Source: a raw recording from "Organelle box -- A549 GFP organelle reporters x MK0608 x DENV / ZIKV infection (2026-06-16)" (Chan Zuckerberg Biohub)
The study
Live A549 human lung adenocarcinoma cells, each well carrying one GFP organelle marker and one mCherry virus reporter, are filmed with or without dengue or Zika virus, and with the antiviral MK-0608 (blocks viral genome replication) or its solvent DMSO.

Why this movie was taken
One of 16 fields of the dengue + DMSO condition with this marker; the others are uninfected + DMSO, uninfected + MK-0608 and dengue + MK-0608. Nobody chose it for what it shows. Top left: GFP-TOMM20 (mitochondrial outer membrane). Top right: label-free phase, one plane. Bottom left: mCherry reporter pAL40, a dengue infection sensor; from general knowledge, not the record, such sensors are anchored in the endoplasmic reticulum and move into the nucleus once the viral protease cuts them. Bottom right: merge, GFP green, mCherry magenta. Four frames, at 0, 6, 12 and 18 h after the first; filming began a few hours after virus was added (exact delay and dose not given). 0.353 µm per pixel. Spinning-disk confocal; GFP is a maximum projection that may miss part of the cells' depth. Gamma 0.7, fixed contrast; bright parts can saturate. No bleaching, drift or focus correction. Cells can move, divide or detach unseen between frames.

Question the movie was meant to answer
Do the sensor's distribution, the mitochondria and the cells' appearance change over 18 h in dengue-exposed, vehicle-treated cells, and if so when and in which cells?

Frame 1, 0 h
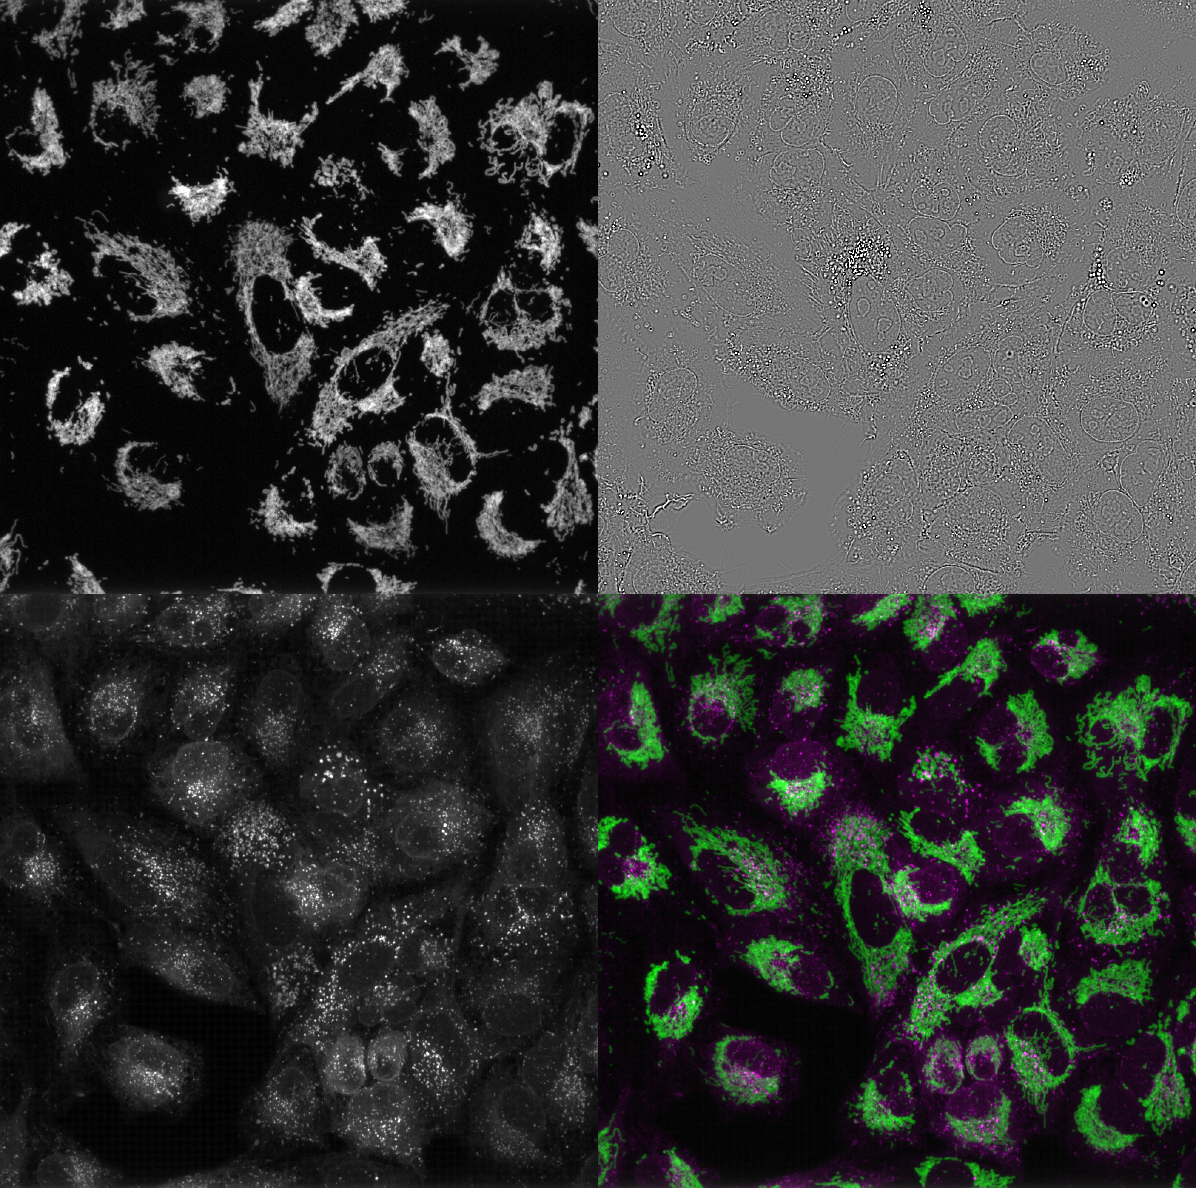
These A549 cells are flat, adherent lung epithelial-type cancer cells. In them dengue virus would release its RNA, translate it at the endoplasmic reticulum (ER) into one polyprotein, and copy the genome on remodelled ER membranes. The viral protease NS2B-3 cuts that polyprotein, and should also cut the sensor, freeing mCherry to enter the nucleus. TOMM20 marks the mitochondrial outer membrane, whose network continually fuses and divides; in other work dengue has been reported to elongate or fragment it, depending on the system. With DMSO only, nothing blocks replication here.

A few hours into exposure, the cells look healthy and give no clear sign of protease activity. The sensor forms a faint cytoplasmic haze plus bright, mostly juxtanuclear puncta, and no nucleus clearly outshines its cytoplasm. The puncta are probably mCherry accumulating in lysosomes, or aggregates, rather than infection. Most mitochondria are dense, threadlike networks gathered to one side of the nucleus, while elongated cells spread them along their axis and a few carry shorter pieces. Two small adjacent cells with matching mitochondrial rings are probably recent daughters. Phase shows attached, nearly confluent cells with intact nuclei and nucleoli; one central cell is packed with refractile granules, so cells already vary before any visible response.

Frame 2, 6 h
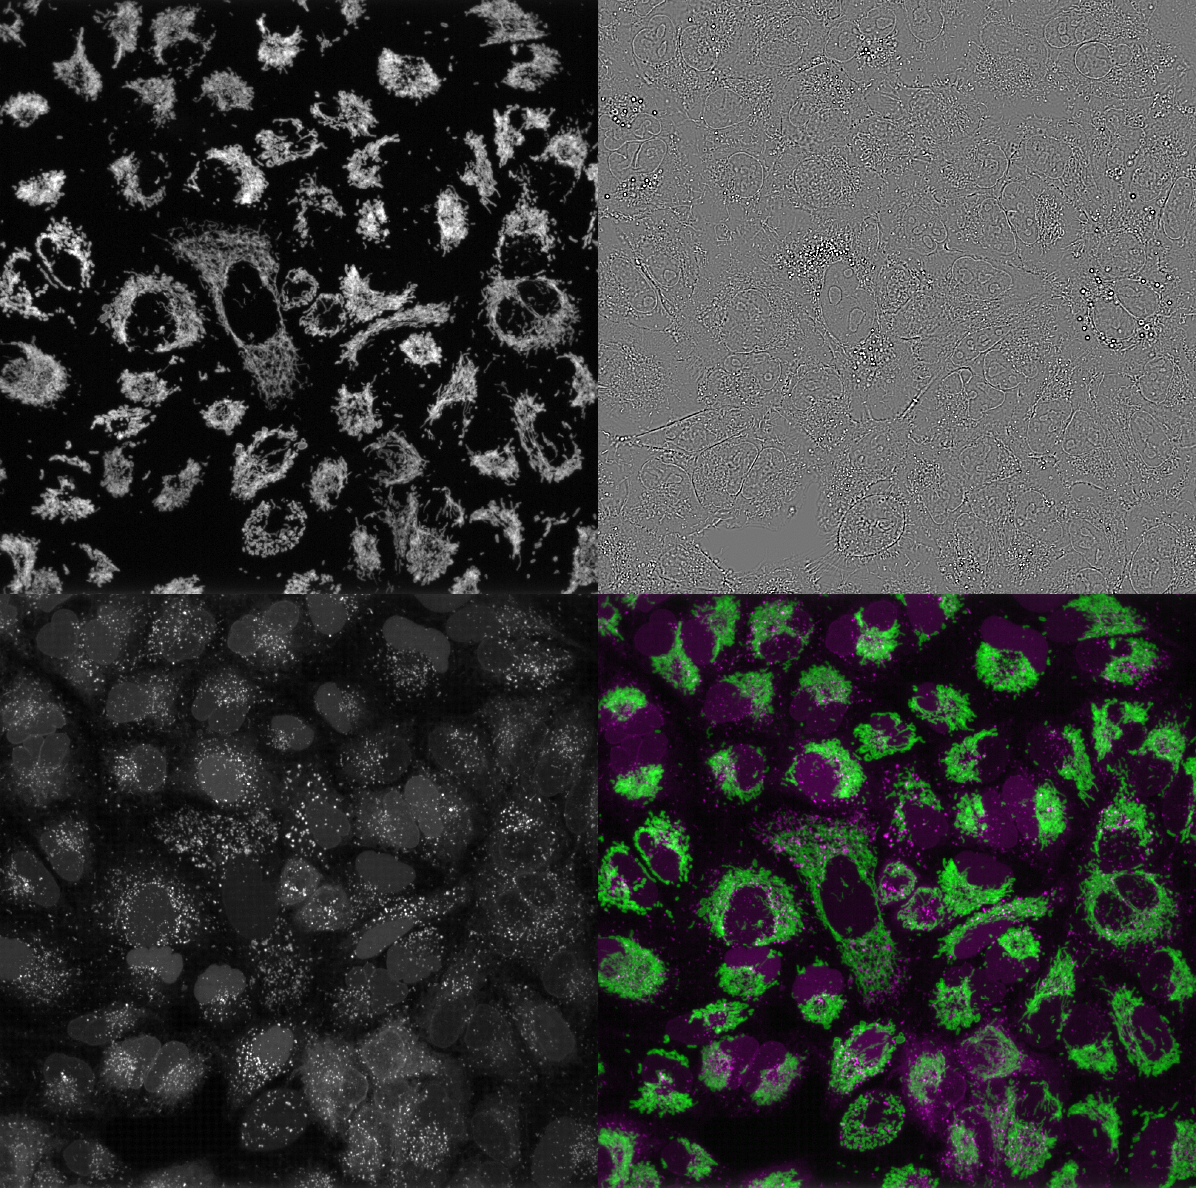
By 6 h the viral protease is probably active in many cells. The sensor now fills many nuclei smoothly, and in roughly a third to a half of them it clearly outshines the cytoplasm, as expected if NS2B-3 cuts mCherry from its ER anchor and it is imported. The cytoplasmic haze has hardly changed overall, so most of the sensor is probably still uncut. Uninfected fields show no such filling at this time, which argues against virus-independent cleavage or leakage. A similar ER-anchored sensor in another cell line began to enter nuclei about 8 h after dengue infection (PMC9640912). Cells differ: a cluster near the lower edge has about twice the haze of its surroundings and no bright nuclei, so these cells are probably uninfected or lagging. Juxtanuclear puncta persist in both groups, supporting the view that they do not report infection.

Mitochondria show no shared response; cells with filled nuclei mostly keep dense networks. One cell near the remaining gap is probably in mitosis: it has rounded up, its mitochondria are short and separate, the sensor spreads evenly through its body with no nuclear outline, and phase shows dense, chromosome-like material at its centre. The monolayer is more crowded and the gap has shrunk from about a tenth of the field to a few per cent, so cells have probably divided and spread, and none is obviously dying.

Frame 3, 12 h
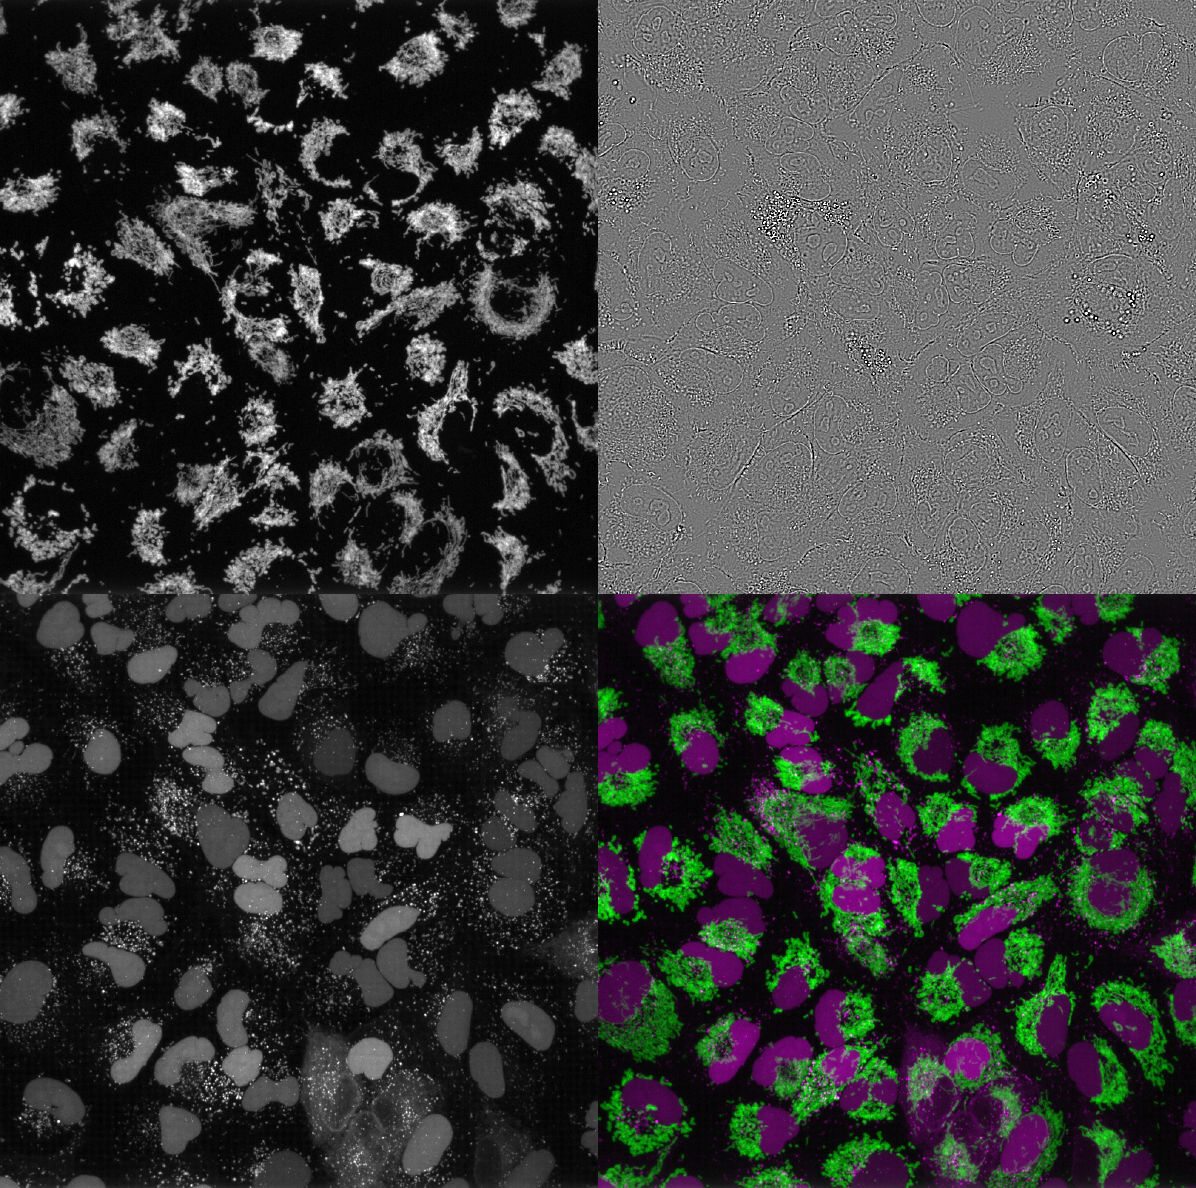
By 12 h nearly every cell has probably become infected, with NS2B-3 continuing to cut newly made sensor. Nuclei are more uniformly filled and about twice as bright as at 6 h, while the cytoplasmic haze outside the holdouts has fallen to roughly a third, so mCherry has accumulated rather than briefly leaked. Uninfected fields keep their haze and unfilled nuclei, so neither bleaching nor time in culture explains this. The granule-packed central cell, whose nucleus was dim at 6 h, now has a filled one. Part of the cluster near the lower edge still holds out: its nuclei stay dark, rimmed by signal that fits intact sensor in the nuclear envelope and ER, although a filled nucleus lies right beside them.

Many filled nuclei are kidney-shaped or lobed, often with mitochondria gathered in the hollow. This need not be viral: phase already showed notched and lobed nuclei at 0 h, and uninfected cells also have them, cupping their mitochondria and puncta. Filling mainly makes the outline easy to see, though an added effect of infection is not excluded. Mitochondria look shorter and beaded in some cells, but others, both responding and lagging, keep long threads, and the share of short pieces across the field is unchanged, so no uniform remodelling is evident. The monolayer has all but closed the lower gap, with no obvious death.

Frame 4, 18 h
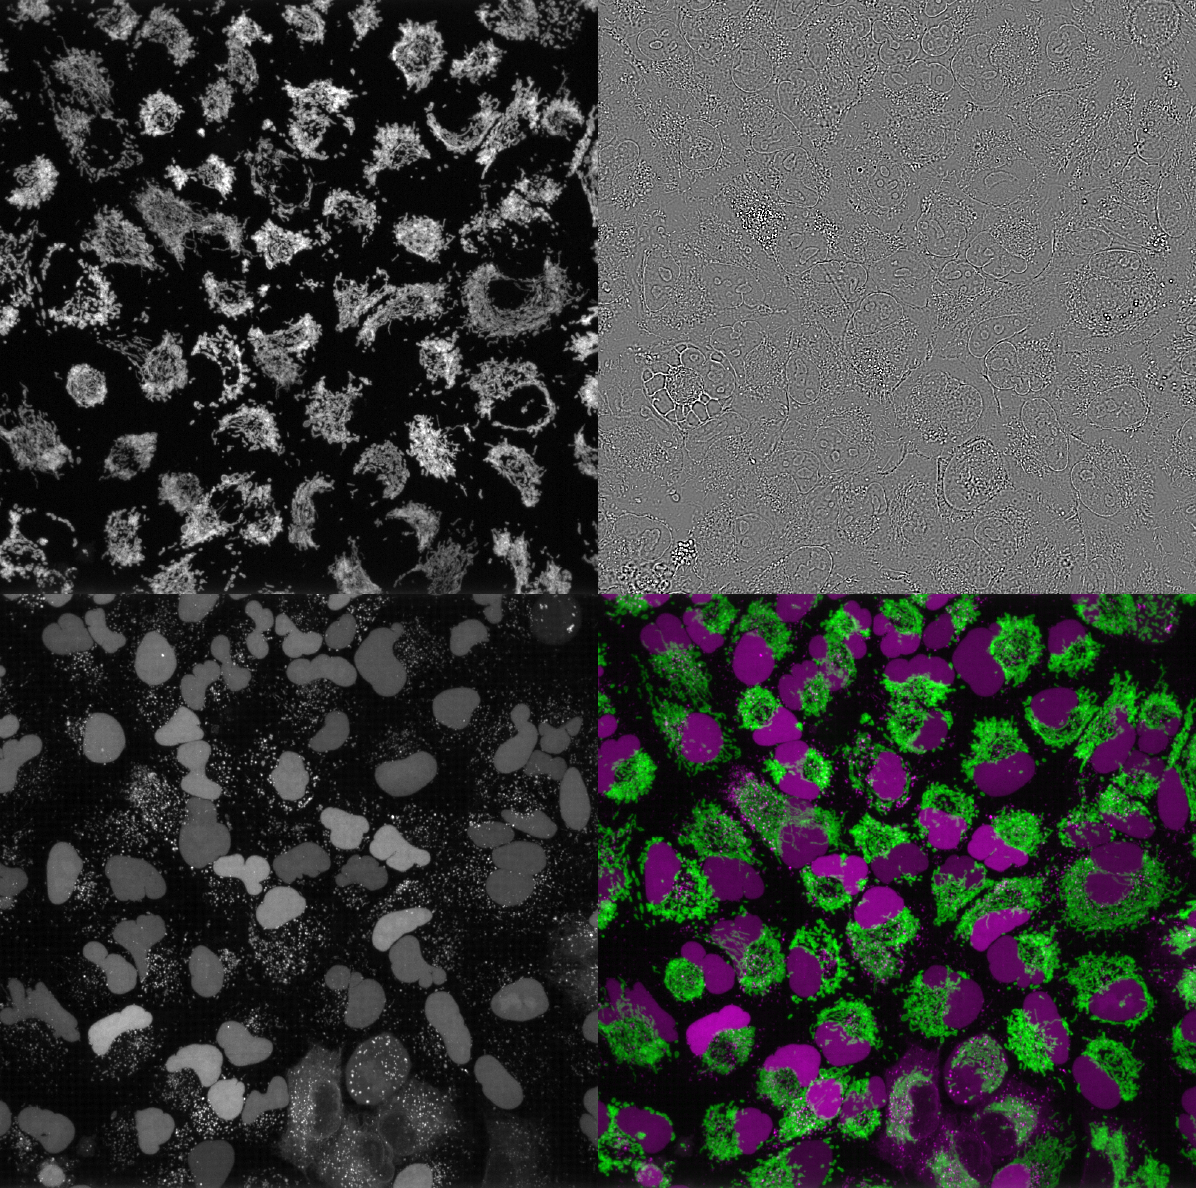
By 18 h sensor cleavage has probably neared its end point: nearly all nuclei remain filled, and most are only about a tenth brighter than at 12 h, although a few continue to gain signal. The cluster near the lower edge still keeps sensor in its cytoplasm and dark nuclei, so these neighbours may share a lineage that resists infection; DMSO would not explain that.

The new change is distress in single cells. One cell at the left has filled with large, tightly packed vacuoles beside a lobed, filled nucleus and a compact ball of mitochondria, perhaps the ER-derived vacuolation described in Zika infection (PMC6971992). Refractile, rounded material with a small bright nucleus at the lower-left edge may be a dying cell.

Two rounded cells look different and are probably dividing. One has replaced the filled nucleus beside the cluster, the other lies at the upper right. In both, the sensor spreads through the whole cell body, as expected if nuclear-envelope breakdown releases a nuclear pool, though stress could also round them. If the first is the cell that had the filled nucleus, sensor cleavage does not prevent entry into mitosis.

Most cells stay attached, and mitochondria still range from beaded pieces to long threads, so no common remodelling accompanies sensor cleavage.

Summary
Dengue translates its genome at the ER. Its protease, NS2B-3, should cut the polyprotein and also the sensor, freeing mCherry to enter the nucleus. At 0 h the sensor was cytoplasmic haze and juxtanuclear puncta, with no clearly filled nuclei. By 6 h many nuclei had filled while the haze was still largely intact, so protease activity probably became detectable between these frames. By 12 h nearly all nuclei were brightly filled and the haze had fallen to about a third, which fits continued cutting and import. Filling rose only about a tenth by 18 h in most cells, perhaps because cleavage nearly matched sensor supply or because synthesis had slowed. A small cluster near the lower edge kept cytoplasmic sensor and mostly dark nuclei throughout. Filled nuclei were often lobed around mitochondria, but so were nuclei at 0 h and in uninfected cells. The monolayer closed its gap and some cells were probably dividing at 6 and 18 h, so widespread sensor cleavage came well before any widespread death. At 18 h one cell was full of large vacuoles, and refractile material at the lower-left edge may be a dying cell.

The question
Largely answered for the sensor. Nuclear filling appears by 6 h, becomes nearly universal by 12 h and persists at 18 h, except in the lower-edge cluster and a few cells at the margins. One uninfected field with each treatment showed no comparable filling or loss of haze over the same 18 h, so the change depends on virus exposure. In two dengue fields given MK-0608 filling was delayed, mostly appearing at 12 h and widespread but incomplete at 18 h. MK-0608 acts on the viral polymerase (PMC4862633), so incoming genomes could still be translated; the sensor reports protease, not genome copying, and replication probably speeds its rise. Mitochondria show no shared change: networks, threads and beaded pieces coexist in every frame, and the share of short pieces stays steady here and similar in uninfected fields, although projection limits finer judgement. Appearance changes modestly: crowding rises, as it does without virus, and strong vacuolation affects one cell at 18 h. Six-hour gaps prevent exact onset times and secure tracking of moving cells, and one well per condition limits generality.

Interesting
First, lower-edge cells resist sensor cleavage beside responding neighbours, and their haze is about twice that of surrounding cells by 6 h. They may be a lineage with poor viral entry, strong interferon defence or an uncleavable sensor; abundant sensor alone should not keep the nucleus dark. The pattern is clear, the cause unknown. Lineage tracking, then staining for dengue envelope protein and double-stranded RNA, would separate uninfected cells from sensor failures.

Second, filled nuclei lobed around mitochondria invite a viral explanation, yet uninfected A549 cells have similar nuclei. I am confident that lobing alone does not report infection, and unsure whether infection makes it commoner. Compare outlines, using a DNA dye, at matched density across all four conditions, and image ER and viral RNA.

Third, punctate signal falls by about a fifth in responding regions from 0 to 18 h, while the holdout region and uninfected fields change little. Puncta may be lysosomes fed by ER-anchored sensor, a supply that cleavage removes. Bleaching alone fits poorly, since nuclei brighten. I am moderately sure of this small difference and guessing at the mechanism. Lysosome co-labelling and blocking autophagy would test it.

